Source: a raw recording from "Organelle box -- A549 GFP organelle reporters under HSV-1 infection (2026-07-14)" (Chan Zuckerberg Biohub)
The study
A collection of live A549 human lung adenocarcinoma cells, each well carrying one GFP-tagged organelle marker, filmed uninfected or with mCherry-tagged herpes simplex virus 1 (HSV-1) at MOI 3. For this marker there are 32 infected fields (wells C1, D1) and 16 uninfected fields (A1, B1).

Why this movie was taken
It is one infected field among many, not chosen for what it shows. Top left: GFP-tagged NCLN, an endoplasmic reticulum marker (maximum projection, which may not span the cells' whole depth). Top right: label-free phase, one plane. Bottom left: the virus's mCherry, which fills infected cells, one plane. Bottom right: Hoechst (DNA), one plane. Spinning-disk confocal, 0.351 µm per pixel. Seven frames, at 0, 3, 6, 9, 12, 15 and 18 h after virus was added. Cells can move, divide or detach unseen between frames. Fluorescence is shown at fixed contrast with gamma 0.7; the brightest parts can saturate. Bleaching, drift and focus are not corrected. Fields of one well may overlap and are not independent replicates.

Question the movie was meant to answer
Over 18 h after virus is added, do the ER reporter, cell shape, viral mCherry signal and nuclear DNA stain change, and if so when and in which cells?

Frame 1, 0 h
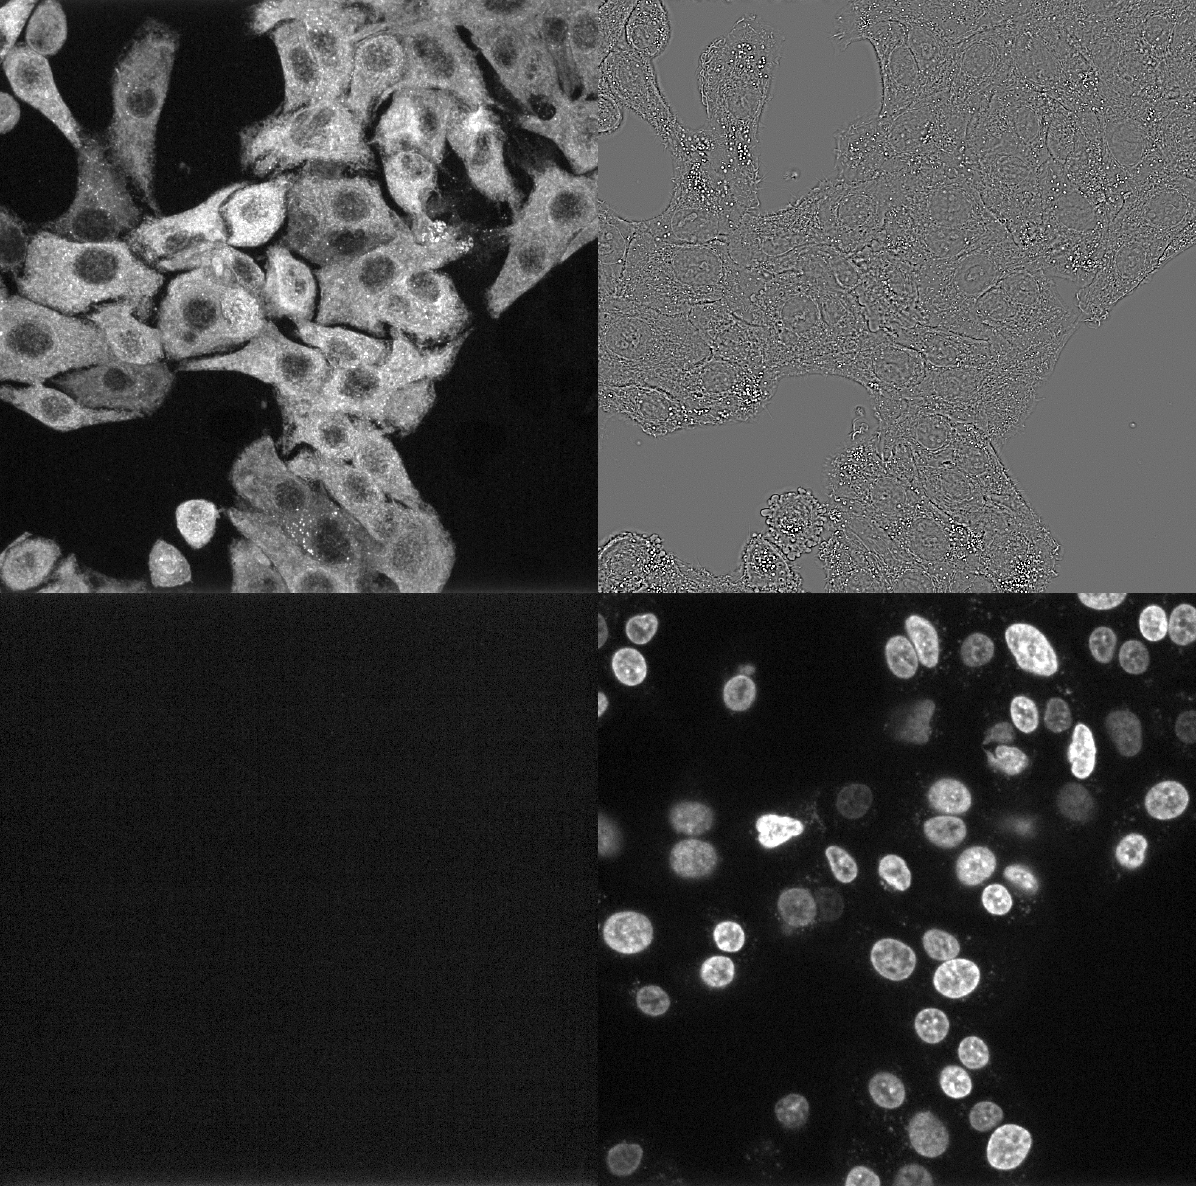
These A549 cells, an epithelial lung cancer line, carry GFP on NCLN (nicalin), an ER membrane protein. Other work places it in a complex with NOMO and TMEM147 at ribosome-bound translocons, where multi-pass membrane proteins are inserted. HSV-1 is known to deliver its genome through nuclear pores, replicate it in the nucleus, make its glycoproteins at the ER, and send capsids out through the nuclear envelope, which is continuous with the ER. The experiment therefore asks whether infection remodels the ER, chromatin and cell shape, with mCherry reporting when each cell expresses viral genes.

At 0 h the cells look essentially uninfected. No mCherry rises above background, as expected before viral expression, so this frame cannot show which cells will become infected. NCLN fills the cytoplasm and leaves the nuclei dark, with a faint nuclear rim in some cells. Its level differs between neighbours, probably through expression and cell thickness, and a few cells hold bright puncta, perhaps aggregates or lysosomal material. Most cells lie flat in a patchy, cohesive sheet, but a few near its lower edge are already compact, so rounding alone will not prove infection. Most nuclei are smooth ovals with mottled chromatin; one bright, irregular nucleus may be condensing. Dimmer nuclei may partly lie outside the single Hoechst plane.

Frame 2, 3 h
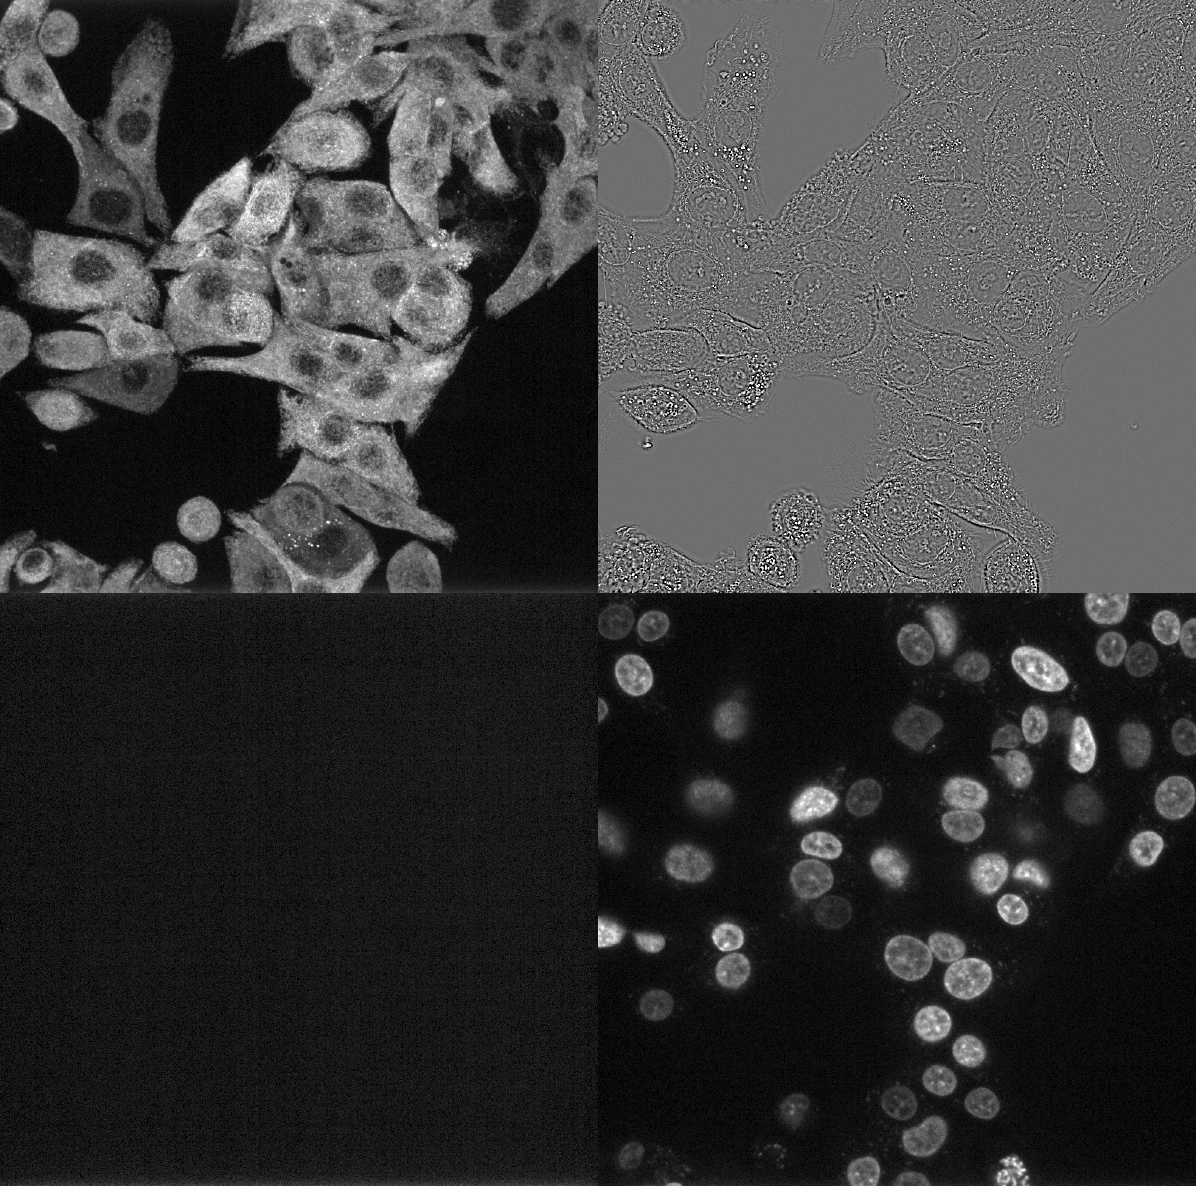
The infected cells have not yet made detectable viral mCherry, so at 3 h the virus is probably still entering, uncoating and starting early gene expression, below what this reporter shows. NCLN still fills the cytoplasm around dark nuclei, with no consistent ER remodelling.

The sheet is nevertheless active. Cells shift and reshape, and several, including some at its left and lower edges, become more compact, so the area they cover falls from about 62 to 58% of the field. Two uninfected fields spread slightly over the same interval, so an early virus effect is plausible, but motility, mitosis or well differences remain possible and no single cell can be assigned. At the lower edge, one rounded cell now has chromatin in coarse, bright clumps where a large, bright nucleus lay nearby before, probably mitotic entry, though apoptosis is possible. At the left edge, two compact cells with smaller nuclei occupy the place of one spread cell, possibly an unseen division.

The bright, irregular nucleus I suspected of condensing is now smoother and dimmer, so progressive condensation is unlikely. Many other nuclei are dimmer too, but most of that loss also occurs in uninfected fields, so bleaching or dye loss is likelier than virus.

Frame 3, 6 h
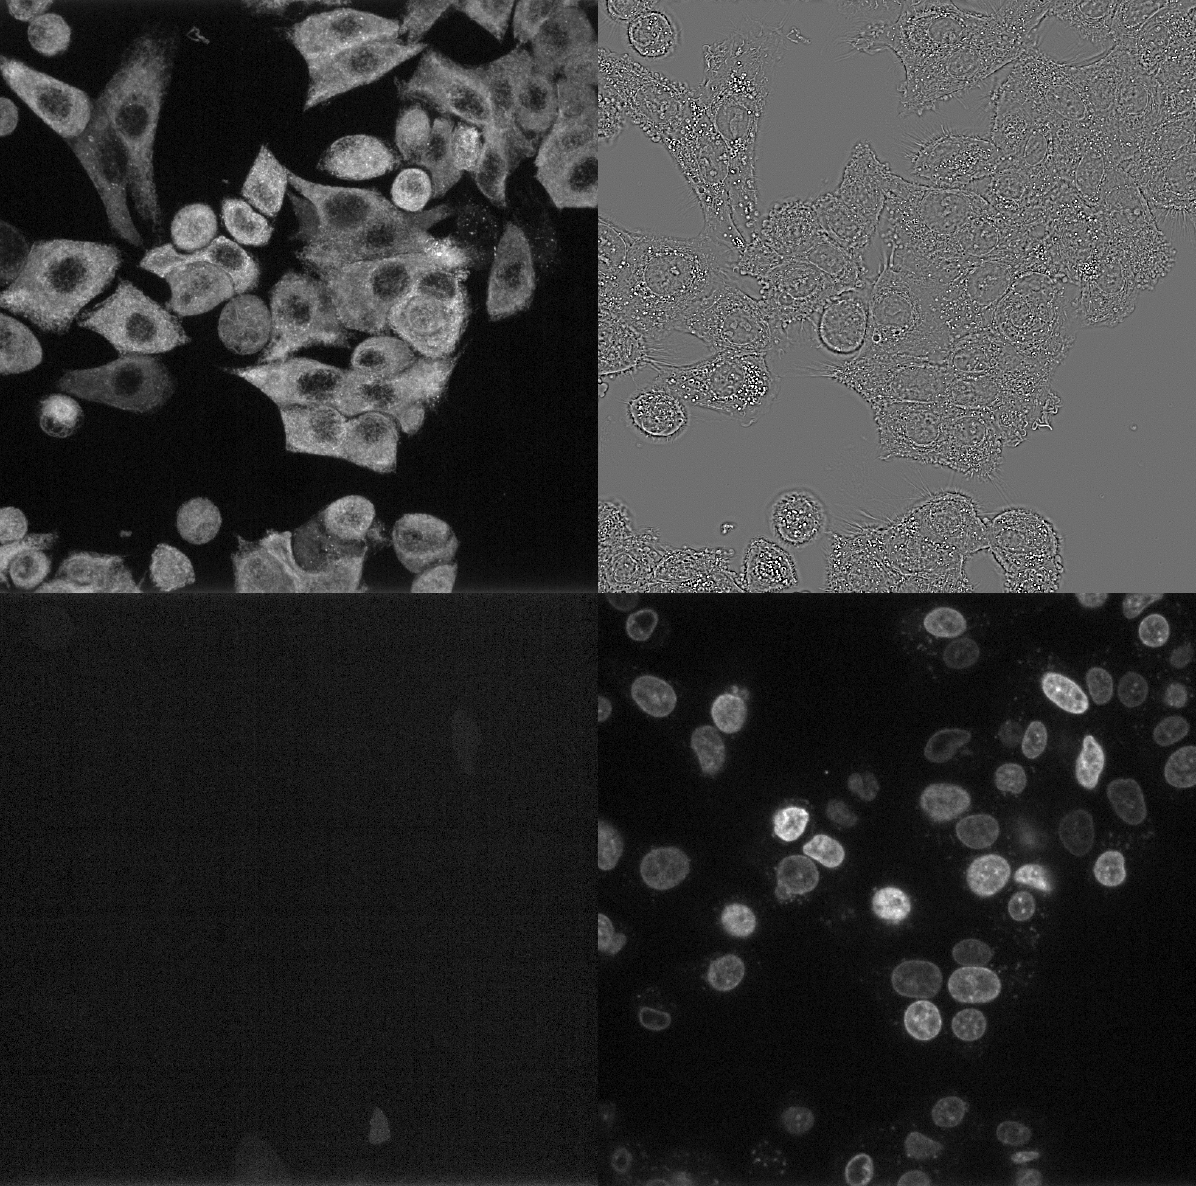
Viral gene expression has become detectable in a few cells. Faint mCherry now marks about five of them, including a rounded cell in the upper left corner, a flatter one at the lower edge and, barely above background, the rounded cell at the left. Infection is therefore asynchronous, though mCherry-negative cells may simply be below detection.

Those three cells have nuclei with a Hoechst rim and a darker interior. So does an isolated compact cell at upper centre that shows no mCherry, so nuclear change may precede detectable reporter. In other HSV-1 infections, growing replication compartments push host chromatin to the nuclear edge (PMC6832731), so this is probably an early viral effect; focus could mimic part of it.

The sheet is also loosening: cells have retracted, trailing fine fibres, gaps have opened, and more cells are round. Covered area has fallen to about 47% of the field, while two uninfected fields kept spreading, so weakened adhesion linked to infection is likely. Rounding nevertheless extends well beyond the mCherry-positive cells. The lower-edge cell with clumped chromatin has been replaced by two adjoining nuclei, so it probably divided. NCLN still fills the cytoplasm and looks denser in many compact cells, probably because they are thicker rather than because the ER was rebuilt.

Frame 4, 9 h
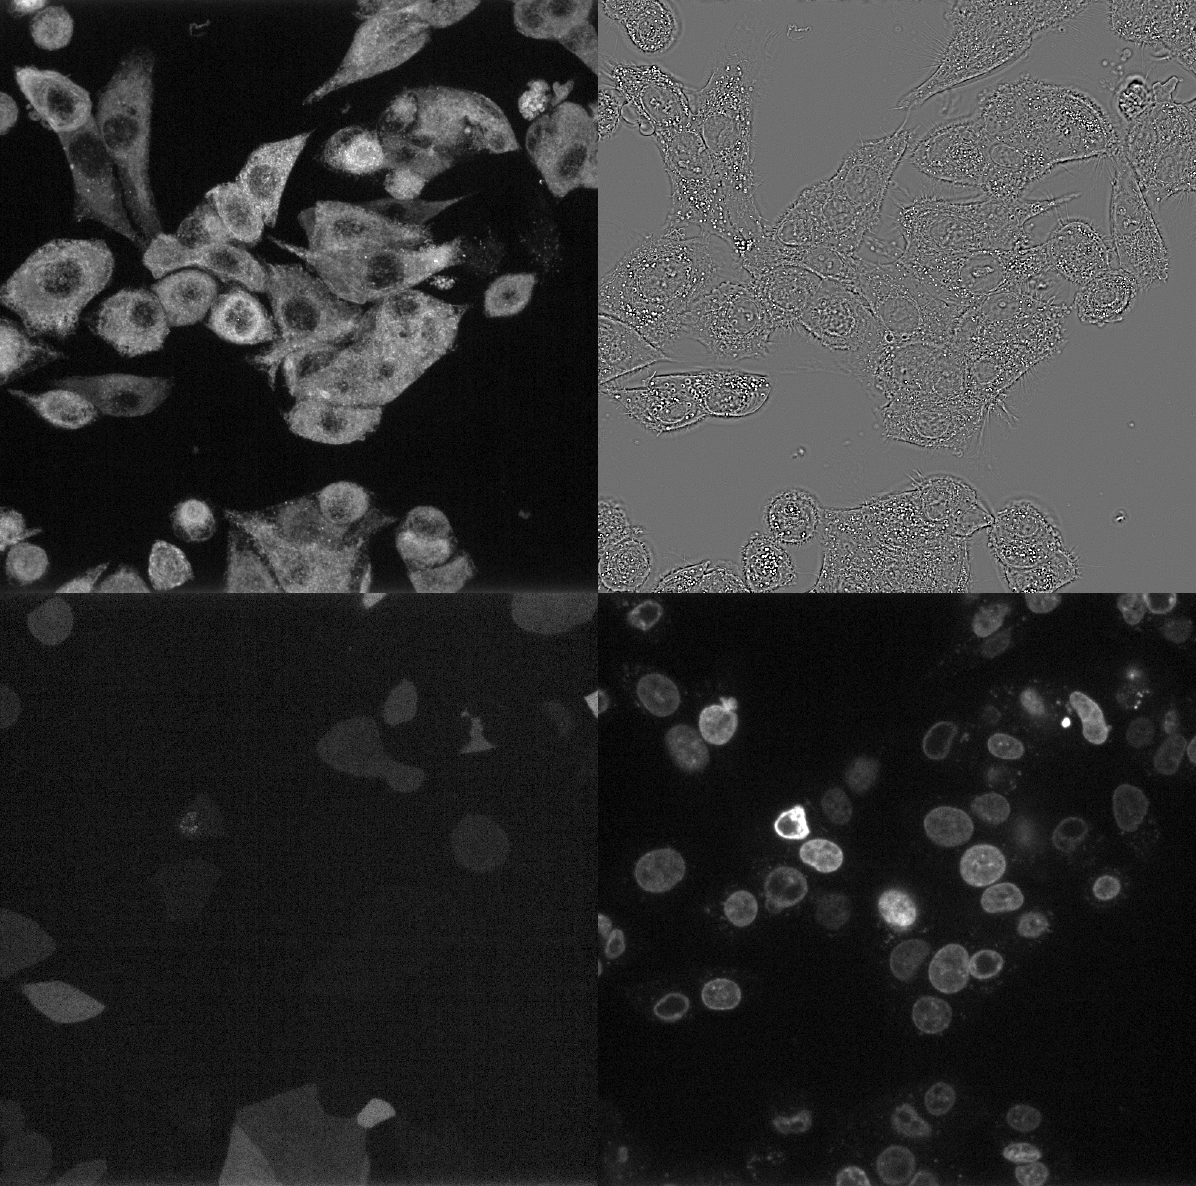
Viral gene expression has spread and strengthened: about 20 cells now contain mCherry, still at unequal levels, so infection is advancing asynchronously through the sheet.

Three cells link this to the chromatin change. The left cell, barely positive at 6 h with a Hoechst rim, is now clearly positive. The compact cell at upper centre, rim-stained without detectable mCherry at 6 h, has become positive, so nuclear change can precede detectable reporter. A bright, mottled nucleus in the sheet's left half became a hollow rim as its cell gained faint mCherry. Replication compartments probably displaced the chromatin in all three.

The left cell has also elongated again, so rounding can be reversible. One faintly positive cell at 6 h now shows only an irregular mCherry patch between neighbours, beside a dense Hoechst spot. Its signal has risen several-fold, so it is probably partly covered by neighbours in this single plane; its death is not shown. A separate upper-right cell is blebbing.

NCLN remains cytoplasmic but forms a denser mass beside the nucleus in a few compact cells, including the upper-centre positive one. ER crowding or thickness could explain this. NCLN boundaries also blur right of centre, where a very faint mCherry haze spans several nuclei; shared cytoplasm is possible, though overlap is not excluded.

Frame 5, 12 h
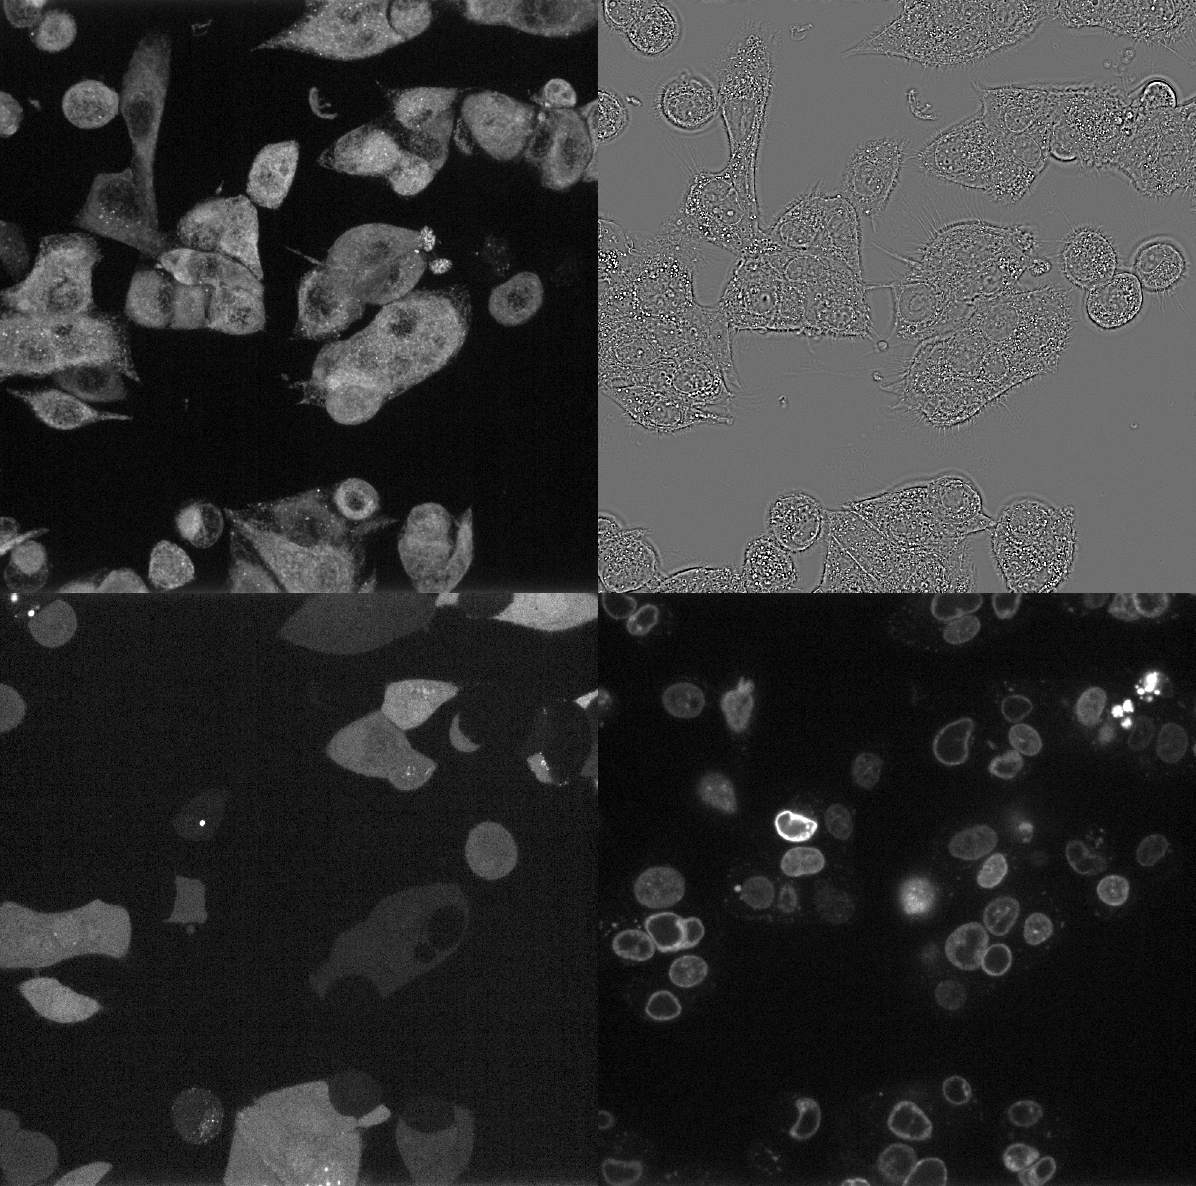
Viral expression is strengthening and the sheet is splitting into compact islands. mCherry has risen in most positive cells, including the elongated left cell and one with almost no visible NCLN, so infection does not require high reporter levels. Others remain negative, including a newly rounded cell at upper left.

Two bodies, at the left edge and right of centre, each carry nearly even mCherry across several nuclei, and NCLN shows few internal boundaries. Shared cytoplasm from virus-driven fusion is now more plausible than I judged at 9 h, though overlap or earlier multinucleation remains possible.

More nuclei are thin Hoechst rims around dark interiors. One in the lower sheet opened from a crumpled outline, probably as replication compartments grew. The blebbing upper-right cell now overlies bright DNA fragments without clear mCherry, suggesting apoptosis of an uninfected or early-infected cell.

NCLN still fills most cytoplasm; in one round lower cell it is packed beside the nucleus, perhaps displaced by rounding.

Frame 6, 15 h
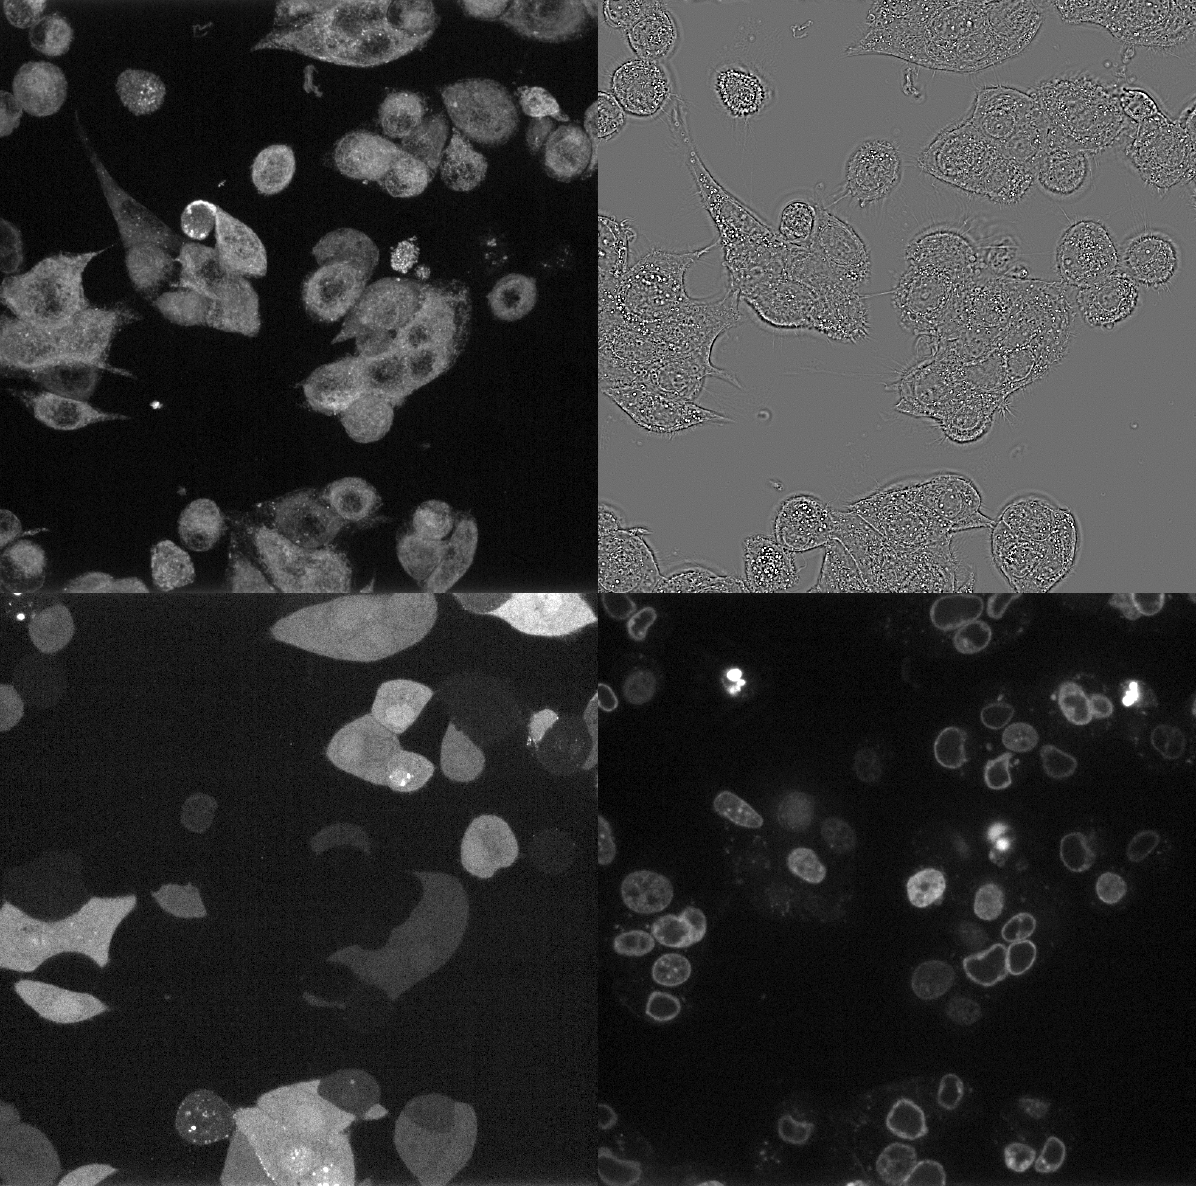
Viral gene expression is still rising, most strikingly in the large spread body at the upper edge, which holds several nuclei and whose mCherry rose about fourfold in 3 h. The newly rounded upper-left cell, negative at 12 h, now seems faintly positive, suggesting rounding can precede detectable reporter.

Shared cytoplasm is better supported right of centre: one mCherry-positive body has continuous NCLN around several nuclear gaps and rim-stained nuclei, while an adjoining cell excludes mCherry. Virus-driven fusion is plausible, but the merger itself was not seen.

Death appears separate from strong reporter expression. The elongated upper-left cell has probably collapsed into a small, rounded, bubbled body with condensed DNA and no clear mCherry, suggesting apoptosis, perhaps before late infection; its nucleus had carried a protruding lobe since 0 h, so a cause unrelated to virus is possible. In the central-left island, a faintly positive cell, probably the one whose mottled nucleus became a rim at 9 h, has rounded tightly, with NCLN concentrated at its edge, perhaps ER collapse in a failing cell.

The lower round cell's NCLN has redistributed, so the packing I noted at 12 h was not lasting ER collapse. Most other cells retain cytoplasmic NCLN.

